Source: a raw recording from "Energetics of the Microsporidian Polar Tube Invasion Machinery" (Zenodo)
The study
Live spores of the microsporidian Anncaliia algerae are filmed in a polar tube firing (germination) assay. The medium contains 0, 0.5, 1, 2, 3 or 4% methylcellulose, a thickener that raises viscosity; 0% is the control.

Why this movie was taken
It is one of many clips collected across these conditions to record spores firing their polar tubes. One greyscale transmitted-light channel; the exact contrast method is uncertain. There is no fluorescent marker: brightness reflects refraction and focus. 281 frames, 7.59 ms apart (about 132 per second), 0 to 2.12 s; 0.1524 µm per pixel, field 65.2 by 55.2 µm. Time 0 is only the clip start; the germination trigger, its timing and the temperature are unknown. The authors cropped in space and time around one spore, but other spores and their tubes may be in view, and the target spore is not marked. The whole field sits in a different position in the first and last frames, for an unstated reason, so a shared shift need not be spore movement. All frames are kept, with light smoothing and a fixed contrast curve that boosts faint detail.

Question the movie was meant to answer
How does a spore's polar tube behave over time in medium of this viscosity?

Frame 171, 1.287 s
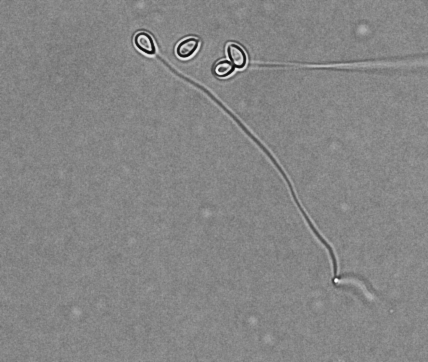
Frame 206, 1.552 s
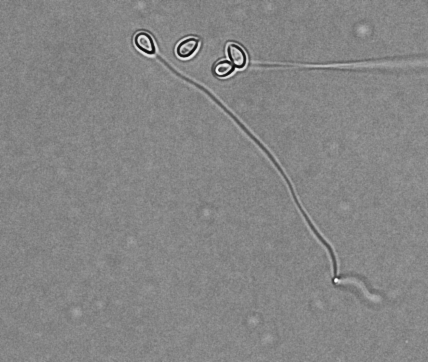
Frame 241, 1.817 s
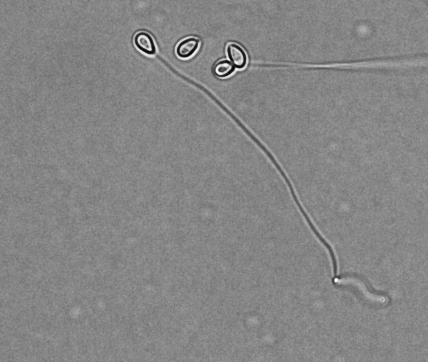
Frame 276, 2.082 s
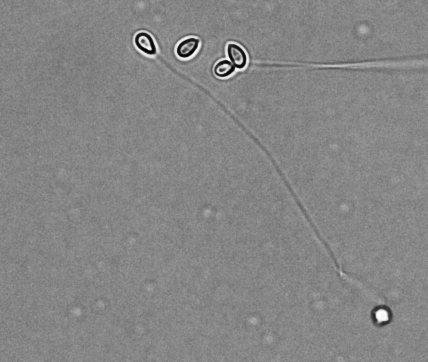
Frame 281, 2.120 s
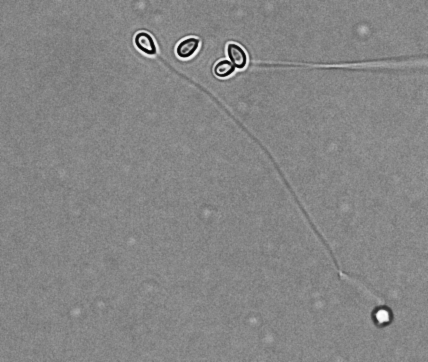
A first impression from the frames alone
The droplet is too large for a thin tube emptied by one passing front: either the tube was wide and preloaded with cargo, or the cargo swelled on exit. Seen: at 1.878 s the droplet is small and the tube still has full contrast. By about 1.95 s the droplet is near 3 µm and a fading front has run from spore to tip at roughly 600 µm/s. Inference: if the front is the rear of the cargo, nearly all the later droplet growth had to come from material already in the roughly 54 µm of visible tube. A 3 µm sphere holds about 14 µm³, which needs a lumen about 0.6 µm wide. A true diameter of 2 µm still needs about 0.3 µm. A 0.1 µm tube holds only about 0.4 µm³. So the tube may dilate and hold most of the sporoplasm during the wait, the sporoplasm may hydrate as it exits, or the front may be a pressure or diameter wave with flow continuing behind it. Cargo-filled tubes being wider than empty ones is known from other work on Vairimorpha necatrix, but a volume balance in one live event would separate these models.

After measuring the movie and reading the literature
Parasite's injection tube may hold much cargo
In one filmed parasite spore, the thin injection tube cleared from spore to tip while a drop grew at its end, and an approximate, model-dependent calculation suggests that the tube held roughly half of the drop's material, which a 0.1 µm wide tube could not hold at the drop's own density.

A microsporidian spore injects its contents, the sporoplasm, through a hair-thin tube. The first reader noted that the drop at the tip looks too large for a thin tube cleared by one front.

What could not be tested comes first: true tube width, cargo identity, dry mass and a volume balance in a second spore. The mechanism is therefore inferred from one event.

Seen: tube contrast is steady until about frame 249, then falls in order from spore to tip while a droplet grows, in a registered movie without repeated frames. The ordered step speeds up, from about 290 to roughly 1,800 µm/s, the latter over one or two frames. It is only part of the story: at frame 257, when it has reached 40 µm, 57% of the contrast loss has happened and 33-41% of apparent droplet growth is still to come. The remaining fade is tube-wide and mixed with focus drift. So the single passing front of the report is not what the pixels show.

The 3 µm diameter includes diffraction rings. Simulated spheres fit 2.0-2.2 µm, or 4.2-5.6 µm3; 14 µm3 would exceed the whole 8.8 µm3 spore. The puzzle survives: a 0.1 µm lumen over 54 µm holds 0.42 µm3. With the droplet as internal standard, the tube loses material equal to 2.1-3.2 µm3 at droplet density, 44-71% of the droplet, or a 0.22-0.27 µm effective lumen. This assumes bright field where the paper names a DIC objective, guessed apertures, a fitted display curve and few accepted fits; twofold error is plausible. Tube width is diffraction-limited and shows no narrowing.

The best reading, about even odds, is that the tube already carries much of the cargo. Flow continuing behind the front, and dense cargo that swells on exit, both remain open. Loading during the pause is not supported, because contrast is full from elongation on, though early filling may be uneverted tube.

Fading with droplet release occurs in 4 of 5 other movies. Spore-first order was measured in one; a partial trace in another ran the opposite way.

The source describes the pause, expulsion, volume loss and buckling, assuming 100 nm. Wider cargo-filled tubes are known from V. necatrix cryo-tomography, up to 190 nm. In the passages and abstracts searched I found no live clearing front or volume balance. This is a new, approximate case of a known kind.

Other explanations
1. Flow or pressure/diameter wave continuing behind the front (about 0.25; overlaps the main reading). For: tube-wide second fade and 33-41% of apparent droplet growth after the ordered step reached 40 µm. Against: growth by dark-ring size ends by about frame 261-264; focus drift confounds the late fade.
2. Narrow 0.1 µm tube with concentrated cargo that hydrates on exit (about 0.2). For: published ~100 nm diameter; width data do not exclude it. Against: needs about 5-7 times the droplet's refractive increment; dark-ring size is steady after frame 264 (2.7-2.8 µm), though the bright core and outer edge creep up, with focus drift.
3. Focus or tube-height change. Not the sole cause: the ordered step occurs while neighbours change little. It may add to the late fade, hence to the balance.
4. Diffraction/display. Explains most of the excess over 2 µm, but a 2 µm droplet still exceeds a 0.1 µm lumen about tenfold.
5. Spore-wall buckling as the drive. Compatible, not testable here: neighbours changed as much as the fired spore.

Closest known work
Nearest: PMC10931468 (opened in passages). V. necatrix cryo-ET: cargo-filled tubes >120 nm (range 60-190 nm), empty tubes narrower with thicker walls; internal diameter nearly doubles, volume quadruples. Same: filled tubes carry more and are wider than empty ones. Differs: static snapshots, another species. Left as new: one live, time-ordered clearing with an approximate volume balance in A. algerae.
PMC7526891 (opened in passages): A. algerae, nuclei deform to pass a ~100 nm tube, spore 8.8 µm3, asks how a 2-3 µm sporoplasm fits. Same puzzle; no clearing front or balance in the passages read.
PMC10942582 (opened in passages): source paper, see above.
PMC7021473 (abstract only): isolated N. bombycis sporoplasm 3.64 µm, other species.
PMC10865828 (abstract only): polaroplast passes through the tube and forms the sporoplasm membrane.

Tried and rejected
Constant 600 µm/s front: rejected by curved arrival times. All-arc two-step fits: unstable, noisy near spore and kink; only 7-41 µm used. Drain-law fit: parameter at its bound, not used quantitatively. Tube width as a test of dilation: uninformative, no narrowing seen. Spore shrinkage at discharge: a small length change matched by equal image change in unfired neighbours. Tube loading during the pause: not seen. Calibration of droplet size from spores in MC1 spore 1: objects merged or out of focus. Spore-first order in MC1 spore 1: the by-eye impression in my first draft is withdrawn; the partial trace showed the opposite. MC0 spore 14 trace: output truncated. Could the image processing or projection make the result? The movie is a 2D transmitted-light view with light smoothing and an asinh curve with saturation. These enlarge the apparent droplet, compress the full/empty ratio and hide tube running in depth (extra length would lower the lumen needed). They cannot by themselves make a time-ordered fade; my path averaging could blur or bias its speed.

